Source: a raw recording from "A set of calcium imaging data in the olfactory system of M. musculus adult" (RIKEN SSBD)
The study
In vivo two-photon GCaMP imaging at several stages of the adult mouse olfactory system (sensory neuron cell bodies, their axon terminals in glomeruli, mitral/tufted cells), comparing activity during nasal airflow and during odors at several dilutions.

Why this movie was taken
It is one of many trials collected to compare odors and airflow patterns; it was not chosen for what it shows. It films mitral/tufted cells of the olfactory bulb (dendrites in glomeruli, inferred) in a living mouse; GCaMP variant not recorded. Odor guaiacol 1:1000 (inferred from label); periodic airflow, one artificial sniff per 0.6 s (inferred). Stimulus times are not recorded; odor onset near 54 s is inferred from sampled trials of the series. Both panels show the same 509 x 24 µm strip (0.66 µm per pixel, enlarged 3x). Top: fluorescence, fixed contrast. Bottom: dF/F against the 47-52 s mean: black no change, red +30%, yellow +80%, white +150% or more, blue -25%, cyan -50%. 207 frames, 0.106 s apart, each the mean of 3 scans, covering 47.0-68.8 s of a 76 s recording. Blurred; detector offset not subtracted; no motion or bleaching correction, so tissue movement can also change dF/F.

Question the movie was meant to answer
Does mitral/tufted fluorescence change with sniff-like airflow or with the odor, and if so when and where along the strip?

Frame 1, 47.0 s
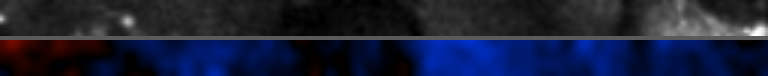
Mitral and tufted cells, the output neurons of the olfactory bulb, probably fill this strip with their apical dendritic tufts. In the bulb generally, each tuft receives glutamate from sensory axons sharing one odorant receptor, within a single glomerulus, while periglomerular and granule cells shape its firing by inhibition. Depolarization admits calcium, so GCaMP reports activity, smoothed over a few hundred milliseconds. Airflow alone can drive these cells, because many sensory neurons respond to mechanical pressure as well as odorants. The trial asks whether their calcium follows each artificial sniff, 0.6 s apart, and what guaiacol adds, presumably from about 54 s.

Before the odor, the resting tissue is already uneven: dense neuropil with bright processes at one end, moderately labelled patches that could be separate glomeruli, a few small bright spots that may be cell bodies or dendrites, and a dark gap, perhaps a vessel or sparsely labelled tissue. Calcium signal is below its own 47–52 s average over much of the strip, most clearly in the patch bordering the gap, and slightly above it at the opposite end from the dense neuropil. Ongoing activity or airflow rhythm could put these regions in a trough, but one frame cannot exclude tissue movement. The dark gap's dF/F is least trustworthy, since little fluorescence lies beneath it.

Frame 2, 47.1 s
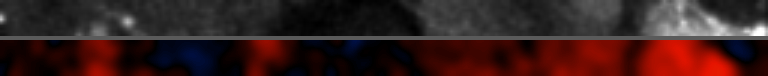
Mitral and tufted dendrites across several neighbouring patches probably take up calcium together, well before the presumed odor, as a shared airflow drive could make them do. Within about 0.1 s, the dense neuropil climbs from slightly below its 47–52 s average to roughly 30% above it and also brightens in raw fluorescence. The patch bordering the dark gap reverses from clearly below average to modestly above it. The outermost part of the opposite end, slightly raised before, falls back while tissue just inside it rises, so the territories are not all at the same stage.

If this is one artificial sniff, sensory axons would be releasing glutamate onto many tufts nearly at once, but only a repeat every 0.6 s would show that. A rise within 0.1 s is not too fast for a quick GCaMP: GCaMP6f binds calcium within tens of milliseconds at most (PMC5138832), although the variant here is unknown. A small pocket beside the brightest processes stays within 5% of its average while its surroundings rise, which marks out labelled tissue that this drive does not reach. Movement cannot be judged from one step, but a bright spot at the opposite end keeps its brightness and place.

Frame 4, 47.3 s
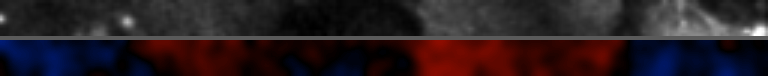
Neighbouring glomerular territories now seem to run out of step: mitral and tufted dendrites in the dense neuropil lose their calcium signal while those in the patch bordering the dark gap hold most of theirs. The dense neuropil falls within about 0.2 s from roughly 30% above its average to slightly below it, dimming in raw fluorescence too. The patch beside the gap climbs for 0.1 s more, to about 20% above average, and has only begun to slip by 47.3 s. Tissue on the far side of the gap rises more weakly, and the end beyond it drops below average.

In other recordings, mitral and tufted cells respond to the same inhalation with a wide range of latencies, which sensory input alone does not account for (PMC6597857); local inhibition could add to it and produce this lag. Dipping below an average that includes active periods need not mean inhibition. The dense neuropil's fall is rapid but does not require movement: GCaMP6f can release calcium with a half-time near 0.06 s at body temperature in vitro (PMC5138832), and a bright spot at the opposite end stays equally bright meanwhile.

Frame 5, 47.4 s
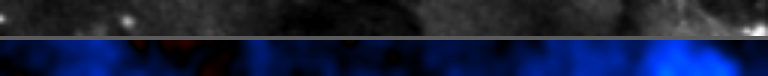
Most of the strip sinks together here, as mitral and tufted dendrites in several territories reach the low part of their calcium cycle one after another. The patch bordering the dark gap goes from about 10–20% above its 47–52 s average to modestly below it in roughly 0.1 s. The dense neuropil, already low, falls further to about 25–30% below, and both dim in raw fluorescence, while the dark gap hardly changes.

A pause between sniffs would end glutamate release and let pumps and buffers clear calcium. The neuropil's fall since 47.2 s spreads over several tenths of a second and a quick GCaMP could follow it, so the speed alone is no evidence of movement. A slip out of focus should also dim small sharp structures, yet a bright spot at the opposite end loses only about 5%, within its ordinary noise, and keeps its place, while the processes in the neuropil dim where they are. Heartbeat or breathing is an unlikely source too, since under continuous airflow this same strip, in other trials, shows almost no such rapid cycle.

The lag between patches therefore remains a plausible sniff-phase difference: the neuropil turned down first and the patch is following it.

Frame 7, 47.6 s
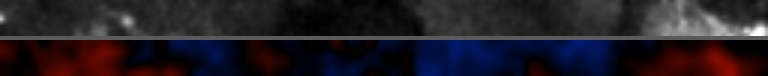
Mitral and tufted dendrites in the dense neuropil start a second round of calcium entry about 0.6 s after the first, the interval of the artificial sniffs. Their signal first sinks further, to nearly 40% below average at its lowest point, then jumps within about 0.1 s to some 5–15% above it, and their fine processes stand out again in raw fluorescence. The patch bordering the dark gap also falls further, but has only partly recovered and remains below average.

The dense neuropil therefore leads this patch again, so the lag repeats. The opposite end rises too, to around 10% above average. It was likewise slightly raised at the start of the first round, so it seems to peak just before the neuropil in both cycles.

Airflow-driven glutamate release would produce the upswing, since GCaMP rises faster than it decays. One repeat is thin evidence for a rhythm, but its interval matches the sniff. A bright spot at the opposite end changes by only a few percent while the neuropil nearly doubles, which does not look like tissue returning to focus.

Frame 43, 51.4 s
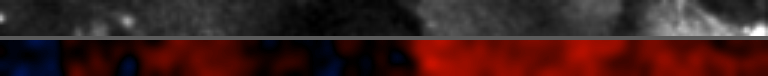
Mitral and tufted cells now appear to follow the artificial sniffs, well before the presumed odor: their tissue repeats the same cycle about every 0.6 s, with no lasting gain. At 51.2 s, six airflow periods after 47.6 s, almost the same pattern returns. The dense neuropil falls from about 30% above average to 30% below over some 0.3–0.4 s, then recovers mostly within 0.1 s, as a burst of sensory glutamate followed by slower calcium clearance would produce.

The order repeats too. Tissue at the opposite end peaks first, the dense neuropil just under 0.1 s later, then the patch bordering the dark gap, which is still high as the neuropil declines. The dark gap itself barely follows the rhythm. Glomerulus-specific input and local inhibition probably set these lags.

The brightest isolated spot at the opposite end holds its brightness to within a few percent through each cycle and hardly moves, so shifting focus does not explain the swings. In other trials of this strip the rhythm vanishes when airflow is continuous, which ties it to the airflow pulses rather than to heartbeat or breathing.

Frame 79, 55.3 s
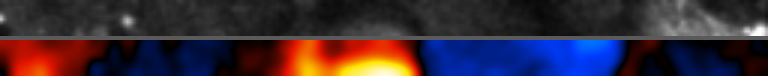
Guaiacol has probably arrived and is recruiting some glomeruli while quieting others. Between 54.6 and 54.7 s, mitral and tufted dendrites at the opposite end jump from near baseline to roughly 85% above average, and a dome-shaped territory appears within the dark gap, reading above 150%, with a narrower neighbouring band beside it rising to over 100%. That gap therefore holds labelled tissue, probably a glomerulus dim at rest, and not simply a vessel as I suggested. Its low baseline inflates the percentage, but the raw brightening is plain.

Tissue between the end and the gap joins about 0.1 s later and falls slightly below average by 55.3 s, while the dome's core is still near 100%, so calcium clears unevenly, perhaps because sensory input outlasts the sniff there.

The patch bordering the gap now peaks only about 10% above average, and its side toward the dense neuropil stays below throughout. Lateral inhibition could explain this, as could weaker sensory input. The dense neuropil keeps roughly its usual swing, riding slightly higher, and a bright spot barely changes amid rising tissue, arguing against a global focus shift.

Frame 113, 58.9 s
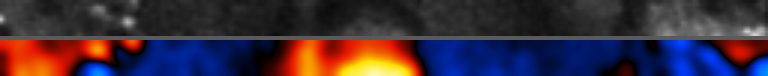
Guaiacol still drives the recruited glomeruli about four seconds after its presumed onset, each sniff adding a calcium pulse with its own timing. Dendrites at the end opposite the dense neuropil peak first, at about 120% on average and above 150% in places by 58.3–58.4 s, much as they have since the second odor sniff, so adaptation is slight. They fall to only about 10–15% before the next pulse. The dome peaks about 0.1 s later and its core stays near or above 90% between sniffs, so its calcium does not clear fully. Lasting sensory input or slower extrusion could explain that. The patch bordering the gap lags, peaking modestly at 58.5–58.6 s.

New spots light up beside the recruited end from the second odor sniff onward and pulse with it, while a nearby patch that was bright in the airflow rhythm dims. The bright spot next to them keeps its brightness and place, and the same pattern returns in other trials of this strip, so these are probably odor-recruited and odor-suppressed dendrites or cell bodies rather than moved tissue.

The dense neuropil has lost more than half of its sniff swing and lies about 8% below average, so adaptation or inhibition is probably damping it. The deficit on the patch's neuropil-facing side has also eased, which makes my lateral-inhibition suggestion at 55.3 s less secure.

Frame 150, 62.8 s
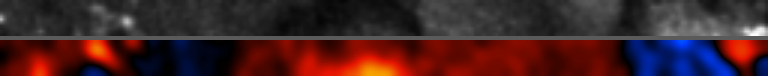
Guaiacol drive ends abruptly near 60.6 s while the sniff rhythm carries on. Until then each sniff refilled the dome; at 60.7 s it fails to refill, and its core drops from about 90% to under 40% within 0.4 s. The patch's neuropil-facing side rebounds at once, to about 20% above average on the next sniff. So sharp a change across territories fits odor leaving the nose better than gradual adaptation, and other trials of this strip show the same timing.

The recruited end fades more slowly, its peaks stepping down over several sniffs from about 115% to 95, 80, 54 and then about 35% by 62.5 s, with troughs sinking from just above to slightly below average. Thinning odorant, re-sampled by each sniff, could do this: after odor, other recordings show small transients attributed to incomplete clearance (PMC6597857). The dome keeps a raised floor, cycling at roughly 25–45% and higher in places, which suggests slower clearance or lingering input there.

The patch bordering the gap again swings from about 20% below to 20% above average, across its neuropil-facing side too. Its recovery as the dome falls silent fits odor-linked inhibition lifting, without proving it. The dense neuropil stays below average with a weak swing; since a bright spot elsewhere holds steady, reduced activity explains this better than a tissue shift.

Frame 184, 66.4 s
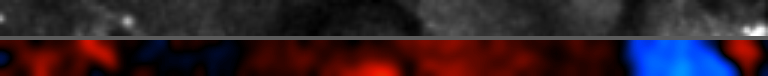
Mitral and tufted cells are returning to the airflow rhythm they showed before guaiacol, although the recruited glomeruli keep some extra response. Dendrites at the end opposite the dense neuropil still jump first, to roughly 30% above average and up to 50% in places, then sink about 15–20% below as calcium clears; that swing is still three to four times the pre-odor one and is no longer clearly shrinking. Pulsed airflow seems to sustain it, because in trials with continuous airflow this end simply settles about 10% below baseline after the odor. The dome's calcium has fallen again, to about 10–25% above average, but never reaches its old baseline. A similar slow tail follows odor under continuous airflow, so repeated sniffs are not needed for it; slow calcium clearance or persistent local excitation is likelier.

The patch bordering the gap now swings from about 25% below to 15% above average, close to its pre-odor range. The dense neuropil instead sinks further, to 30–45% below, and now peaks together with that patch, where before odor it led by some 0.07 s. A bright spot at the opposite end stays equally bright, which argues against general bleaching or defocus. Losing its airflow-driven input, through adaptation or inhibition, would explain the neuropil's decline better than tissue drift.

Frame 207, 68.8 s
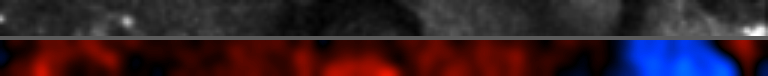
Mitral and tufted cells have settled into a steady airflow rhythm, with little further recovery from guaiacol. Four sniffs after 66.4 s the pattern is almost the same, so the residual response has levelled off. Dendrites at the recruited end fire first, jumping in about 0.1 s to roughly 35% above average, and up to 70% in places, while the other patches are still near their troughs, then losing most of that by 68.8 s. Early receptor input and rapid calcium clearance could explain this. Because the pulses no longer shrink, steadily washing-out odorant explains them less well than a lasting gain in this glomerulus's response to airflow, though a slowly released residue remains possible.

The dome stays about 10–25% above its old baseline throughout, with only a faint sniff ripple. Slow clearance, residual odorant or sustained excitation could hold it up.

The patch bordering the gap falls from about 10% above to nearly 30% below average, then recovers last. The dense neuropil cycles from roughly 45% to 25% below and levels off as that patch is still rising, but the two peak within a few hundredths of a second of each other. The neuropil's mean level has stopped falling, as if it had reached a floor with most of its airflow drive gone. A bright spot stays steady throughout, again favoring airflow-locked activity over a global focus change.

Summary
Mitral and tufted dendrites collect glutamate from sensory axons within glomeruli, and GCaMP reports the calcium that follows, smoothed in time. From 47 to 54 s, several territories followed the airflow pulses: calcium rose and fell about every 0.6 s, in a repeating order, without lasting gain. The dome-shaped glomerulus in the dark gap changed by only about 2% with each cycle then.

At about 54.7 s, guaiacol probably reached the nose. The dome jumped to about 150%, the end opposite the dense neuropil rose to 85% and then to about 120% on later sniffs, and the patch bordering the gap weakened. The dome pulsed with each sniff on a raised floor until about 60.6 s, then fell from about 90% to under 40% within 0.4 s, which favors odor offset over gradual adaptation. Its tail shrank through 68.8 s, while the recruited end's post-odor pulses stopped shrinking after about 63 s. The dense neuropil lost most of its sniff swing and ended 23–46% below baseline; a steady bright spot elsewhere makes lost airflow drive likelier than bleaching or a general shift of focus.

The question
Yes, fluorescence changes with both presumed drives, although neither stimulus was recorded. Airflow-locked cycles are clearest before odor in the dense neuropil and the patch bordering the gap (swings of about ±15–27%). Other trials of this strip under continuous airflow lack them, so heartbeat or breathing is not their source; a small airflow-locked movement is not fully excluded. Before odor the order is the opposite end, then the neuropil just under 0.1 s later, then the patch about 0.15 s after the end. The odor response starts near 54.7 s in the dome and the opposite end, continues with little decline to 60.3 s, and ends sharply in the dome near 60.6 s. Guaiacol specificity and inhibition elsewhere cannot be established from one trial.

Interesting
1. The recruited end swings three to four times more with airflow after odor than before it, and this holds from 63 to 68.8 s. It recurs in a second guaiacol trial with pulsed airflow, but under continuous airflow the end just falls about 10% below baseline. Lingering guaiacol re-sampled by each sniff could drive it, since incomplete clearance follows odor in other work (PMC6597857); a lasting rise in airflow sensitivity could too, and fits the lack of decline. I am confident of the pattern, less of the cause. Measuring odor at the nostril and imaging sensory terminals would separate these.

2. The patch bordering the gap, especially its neuropil-facing side, weakens during odor and rebounds to about 20% above average on the first sniffs after the dome falls. Odor-recruited lateral inhibition could do this, as could weaker sensory input. Confidence is moderate for the link in time and low for the mechanism, because the deficit had partly eased by 58.9 s while odor drive continued. Imaging its sensory terminals and blocking GABA receptors locally would test it.

3. The dense neuropil loses about two thirds of its sniff swing and its mean level sinks by about 35%, in both guaiacol trials with pulsed airflow. Under continuous airflow the same odor instead raises it by about 30%. Pulsed airflow may hold it high beforehand, with odor then adapting or inhibiting that drive. I am moderately confident that this is activity, since a bright spot at the far end stays steady; long airflow-only trials and depth-tracked imaging would test it.

